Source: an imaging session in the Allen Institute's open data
# A repeated film shifts inhibitory activity deeper into visual cortex, and a new clip brings it back

For 27 minutes a mouse watched the same 81-second film over and over. The inhibitory neurons of her primary visual cortex kept following it throughout, but the balance among them changed. A group near the cortical surface slowly lost ground. Another group, scattered through all the depths imaged, was more active during the repeated film than before or after it. Then a different clip appeared, and within seconds the surface cells regained what they had lost over twenty showings.

Running acted more uniformly. It recruited most cells, some before the first step, and strengthened their responses to the film. Inhibition in this patch of cortex therefore seems to reflect both what the animal has been seeing and what she is doing. These observations come from one session in one mouse, with a single change from the repeated film to new material.

## The circuit and the experiment

Cortical interneurons release GABA, and different kinds inhibit different targets. Parvalbumin cells act near the cell bodies of excitatory pyramidal neurons. Somatostatin cells act on their dendrites and on other interneurons. VIP cells mainly inhibit somatostatin cells. Layer 1, just under the surface, has its own interneurons, many marked by the gene NDNF, which inhibit the dendritic tips where feedback from other areas arrives. A shift of activity among these classes can change which inputs a pyramidal neuron listens to.

In this female mouse, about four and a half months old, inhibitory neurons of all classes were targeted with the calcium indicator jGCaMP8s. Eight planes, from 34 to 300 µm deep, were imaged about 11 times a second. They held 393 cell bodies, leaving out cells at the image edge and possible second views of the same cell. I call the three planes at 34 to 112 µm upper (144 cells) and the five below them deeper (249 cells). No cell's molecular class is known. Activity is given as fractional change in fluorescence (ΔF/F), or in standard deviations (SD) of a cell's own signal.

The mouse had no task. She saw 28 clips once each over 26 minutes, then one film 20 times in a loop, then 27 further clips over 24 minutes. "New" here means not shown earlier in the session; her earlier experience and the content of the films were not available. She ran on a disc for 51% of the time, averaging 37 cm/s when she did. The logged film times were 2 seconds early, judging from both the cells' responses and the display's frame count. With that corrected, the cells answered a change of clip within about 0.1 seconds.

The tissue did not stay at one focus. Twenty-eight cells were visible in two neighbouring planes, and over the loop every one of them brightened in its shallower view relative to its deeper one. In 20, the same neuron seemed to strengthen in one plane and weaken in the other. The activity levels below allow for this drift, taking any lasting difference between the two blocks of new clips to be optical. The session therefore cannot reveal lasting plasticity.

## The switch to new clips divides the cortex by depth

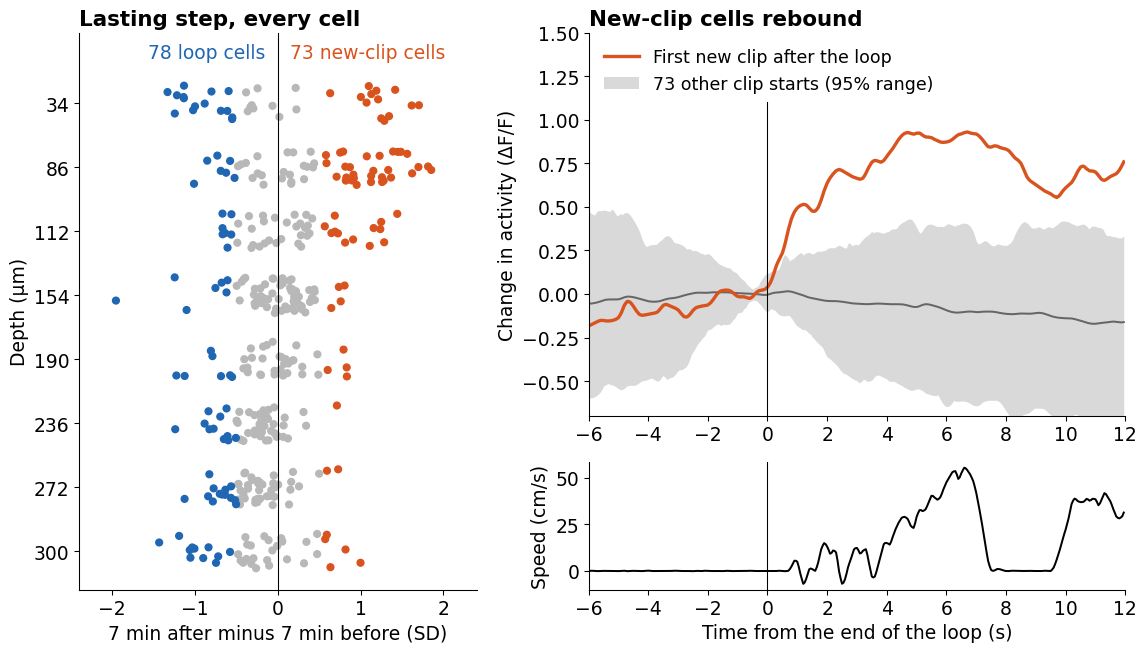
The clearest change came when the loop ended, with the average focus nearly the same before and after. With running and rest weighted equally, 73 cells (19%) stepped up by more than half an SD for the following seven minutes, and 78 (20%) stepped down. I call them new-clip cells and loop cells. They are the two ends of a range, and need not be two cell types.

New-clip cells made up 40% of upper cells and only 6% of deeper ones. They included 31 of the 59 cells at 86 µm, near the lower border of layer 1. Loop cells made up 20% of both upper and deeper cells. Within a plane, nearest neighbours were no more alike than other cells.

On average, upper and deeper cells moved apart by 0.47 SD, whereas the same comparison at times well away from the switch never exceeded 0.24. More than a hundred cells sometimes stepped in one direction at other times, so it is the split by depth that marks this event.

The step belonged to the neurons. Cells seen in two planes stepped alike in both, with a correlation of 0.9. The bodies of new-clip cells brightened by about 12%, while the surrounding mesh of axons and dendrites, the neuropil, changed by only 1%. A plausible source is an input that favours the top of the cortex, such as feedback from other areas.

## One new clip restores the surface cells within seconds

When the loop ended, the mouse had been standing still for several seconds. The new-clip cells rose by 0.21 ΔF/F within the first 0.7 seconds, and the disc first moved at 0.8 seconds. An ordinary change of clip could do as much, but this time the cells kept climbing. Between 2 and 8 seconds they stood 0.83 above their starting level. None of the 73 other clip starts and film restarts produced more than 0.42. The mouse did break into a run, but ordinary run starts late in the loop gave these cells only 0.18 on average, and none of 49 matched the rebound. Over the same seconds the loop cells rose by just 0.06 and the remaining cells by 0.27.

The recovery lasted. Over the next seven minutes the new-clip cells averaged 0.66 during running and 0.43 at rest, above their levels at the start of the loop. The loop cells gave way, falling during running from 0.53 late in the loop to 0.27 in the first half minute and 0.20 over the seven minutes.

Bleaching or exhausted cells would not recover in seconds. The new-clip cells had evidently stayed able to respond, and were probably either being inhibited or had lost an input. What remains open is whether they signal unfamiliar pictures or the arousal that unfamiliar pictures cause. No pupil measurement was available to separate the two.

## The two groups drew apart as the film repeated

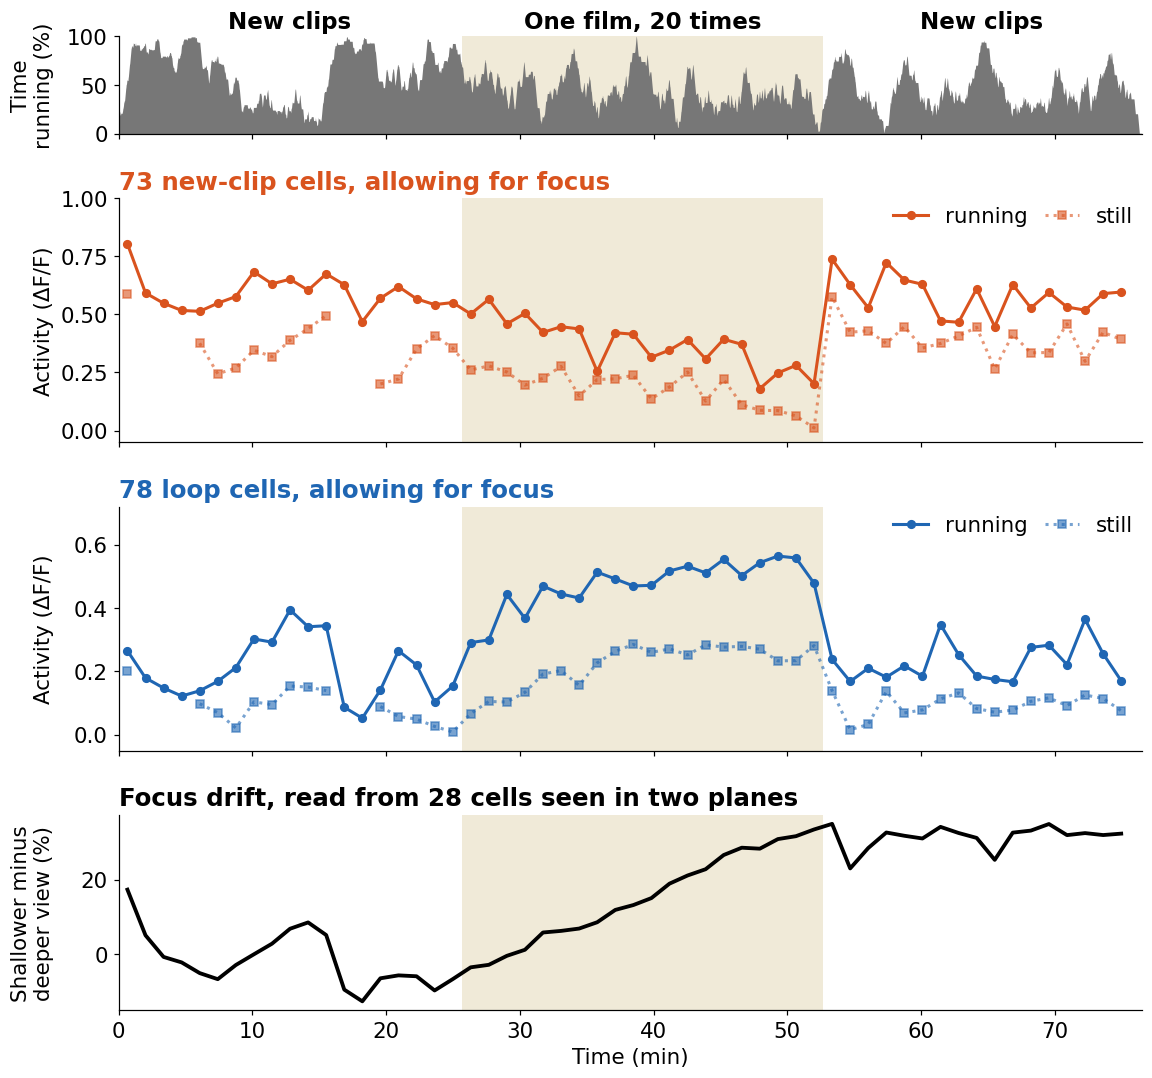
From the first five showings to the last five, the new-clip cells' activity fell from 0.50 to 0.27 ΔF/F during running, and from 0.24 to 0.07 at rest. During running it was already down to 0.35 in showings 11 to 15, which played no part in choosing the cells. The looped film does not seem to have been simply a poor stimulus for them: they were nearly as active in its first two showings (0.53) as just before it (0.57).

The loop cells rose from 0.36 to 0.53 during running, and from 0.13 to 0.26 at rest. They had already jumped from 0.17 before the loop to 0.30 in its first two showings, so some may simply prefer this film. The average over all cells during running barely moved, from 0.34 to 0.35. Changes in the mouse's running, including its recent history, predicted none of the decline and about a quarter of the rise.

These sizes are approximate, because the focus drifted over the same minutes (bottom panel). Depending on how that is allowed for, the new-clip cells lost between 0.1 and 0.4, and the loop cells gained anything from nothing to 0.2. In every case the upper cells as a whole lost ground to the deeper ones, by about 0.4 SD, and the switch moved them back.

Other work suggests a mechanism. As a grating becomes familiar over days, somatostatin cells in layer 4 of visual cortex grow more active and parvalbumin cells less so (Hayden et al., 2021). In auditory cortex, somatostatin cells control the sensory responses of layer 1 NDNF cells, and those responses shrink when sounds are repeated without being paired with anything (Abs et al., 2018). My guess is that the deeper loop cells include somatostatin cells that increasingly suppress NDNF cells above them. If so, that exchange can develop within half an hour of viewing. VIP cells, which are driven by novel images and suppressed by familiar ones (Garrett et al., 2020), could equally be among the new-clip cells.

## Layer 1 holds two teams

The shallowest plane broke the depth rule. At 34 µm, well inside layer 1, 13 of 38 cells stepped up at the switch and 15 stepped down. These two sets were already distinct in the first block of clips, before any repetition. Cells within each set fluctuated together, with mean correlations of 0.45 and 0.31, but the correlation between the sets was 0.01. The division remained when running was allowed for.

Layer 1 here holds at least two intermingled teams that respond to the same event in opposite ways. Interneuron subtypes are known to differ in how they follow brain state (Bugeon et al., 2022), so the teams may be different molecular types with different inputs. That is a guess.

## Running recruits most interneurons, some before the first step

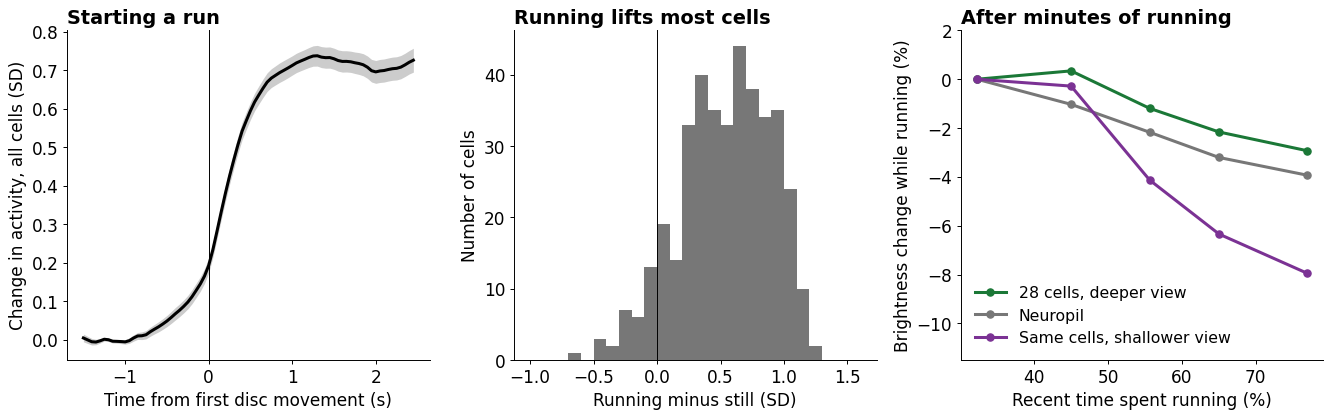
Running raised the activity of 337 cells (86%) and lowered that of only about 15 (4%), judged against time-shifted copies of the running record. It also amplified vision. Comparing the same moments of the film, the swings in activity tied to the film were a median 1.4 times larger during running, among 343 cells reliable in both states. This agrees with the finding that running excites parvalbumin, somatostatin and VIP cells alike during visual stimulation (Pakan et al., 2016).

Across 131 starts from complete rest, the population was already rising 0.3 seconds before the disc moved. In 106 cells (27%), spread over all depths, activity was raised 0.35 to 0.1 seconds beforehand, while the focus was still steady. Sham starts drawn from quiet periods gave at most six such cells. The early rise was small, about a seventh of the response that followed.

Once movement began, the population reached half of its peak in about 0.2 seconds (left panel). Finer differences in timing between cells are unreliable, because the first step jolts the brain: the same neurons reached half after 0.07 seconds in one plane and 0.30 in the next. Stopping mostly just withdrew the drive: 335 cells fell, and the few that rose were all cells that preferred rest.

Cholinergic and noradrenergic axons in cortex become active before walking begins (Reimer et al., 2016), and could supply the early rise. Postural movements too small to turn the disc, or a scene that prompts the run, could also contribute.

## Minutes of running shift and dim the tissue

Running had a second, slower effect of opposite sign (right panel above). It appeared during the new clips, so it does not depend on repetition. The more the mouse had run in the past one to two minutes, the lower the signal in 254 cells (65%), upper and deeper alike. Only three showed the reverse.

At least part of this was the tissue moving. When she had spent more than 70% of roughly the past minute running, rather than less than 40%, the cells seen in two planes dimmed by 8% in the shallower view but only 3% in the deeper one. The same shift appears as a hump in the focus trace about 10 to 16 minutes into the session, when she ran only sporadically. The loop cells were also raised then, at 0.34 ΔF/F with no repeated film at all, though short of the 0.53 they reached late in the loop.

A general dimming remained after allowing for focus, and the neuropil dimmed too, by about 4%. Changes in blood vessels alter two-photon signals (Yogesh et al., 2025), and vessels widened by long running could cast such a shadow. The interneurons might also follow a drive that surges at each start and declines with sustained effort. This session cannot tell the two apart.

## The cells keep reporting the film while their levels change

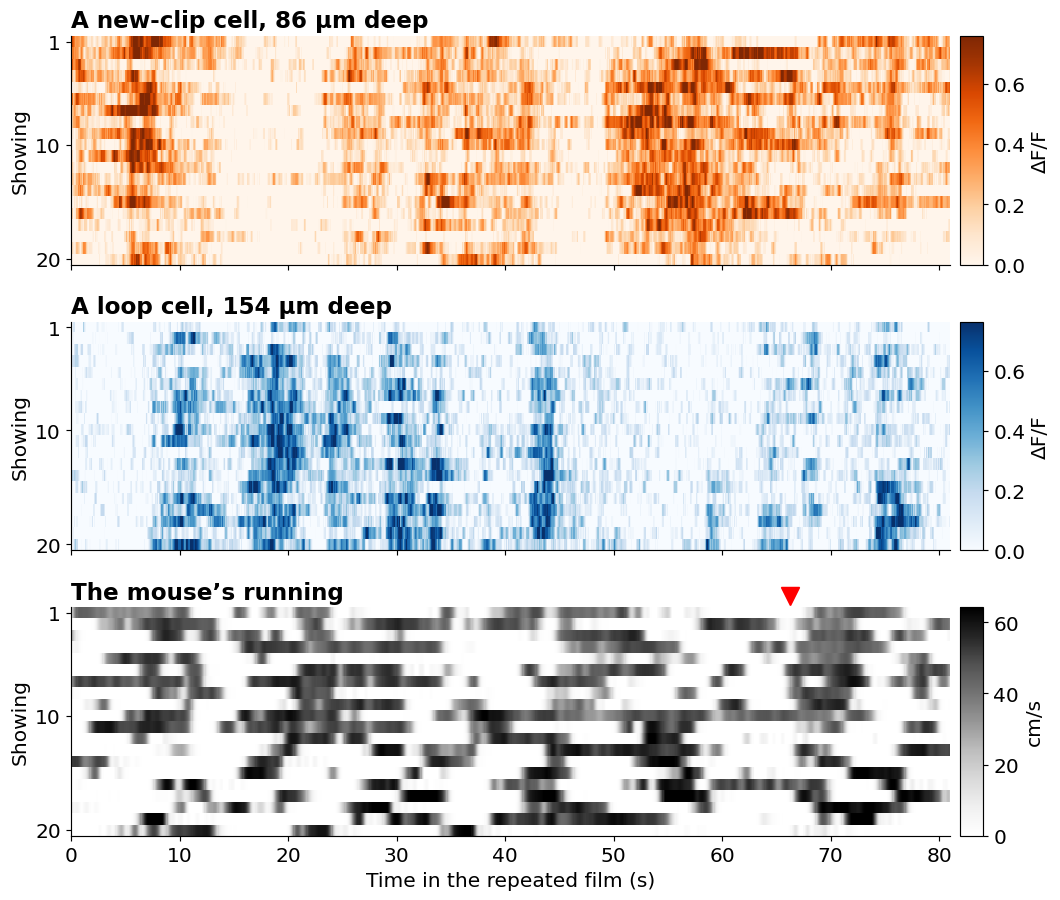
The upper two panels show a clear example from each group. Both cells keep favoured moments in the film as their overall activity changes. All 393 cells followed the film more reliably than chance, with a median correlation of 0.42 between single showings once running was allowed for, and 0.35 after also removing everything shared with the nearby neuropil. In showings held out from the fit, the film explained a median 24% of a cell's moment-to-moment variance, running 18%, and the two together 52%.

Together the cells identified the exact second of the film, out of 81, in 96% of held-out cases, against 3% for shuffled data. Patterns learned from the first five showings still identified 89% of seconds in the last five, once each cell's average level was set aside. The film-locked swings shrank by about a sixth in new-clip cells and grew by about a tenth in loop cells.

The films also supplied steady drive. When the last clip ended, 247 cells (63%) dropped by more than half an SD and only 21 rose, although this happened just once. A likely arrangement is that each interneuron takes its timing from a fairly fixed set of visual inputs, while slower influences set how strongly it expresses them.

## The film also moved the mouse

Although nothing was asked of her, the mouse tended to start running at one point about 66 seconds into the film (red marker). She was running on 4 of the 20 showings at 65 seconds and on 18 at 69.5 seconds. Shuffled showings produced such agreement anywhere in the film with a probability of 0.006.

Over the whole film, her running pattern repeated weakly but clearly across the first ten showings (mean correlation 0.12, p < 0.001) and was no longer distinguishable from chance across the last ten (0.02, p = 0.19), although she was still running at 69.5 seconds on eight of those. Probably some scenes startled or roused her and lost their force with repetition. The film's hold on behaviour thus seemed to loosen over the same period in which the surface cells faded. The session cannot show that one caused the other.

## What this suggests about the circuit

The session shows that interneurons a few tens of micrometres apart can follow the same film and the same runs while their activity moves in opposite directions over minutes. One mostly superficial set is strong while the scenes keep changing, weakens as a film repeats and recovers at once when monotony ends. Another set, found at every depth imaged, is most active during the repeated film and gives way when new clips return.

If the guessed identities are right, a pyramidal neuron's dendrites pass from inhibition by one team of layer 1 cells to inhibition by somatostatin cells as the scene grows predictable, and back again when it changes. Pyramidal neurons were not recorded, and calcium in a cell body is only an indirect measure of the GABA it releases. Identifying these cells molecularly, and repeating the switch with several films while tracking the pupil and holding the focus, would test the idea.

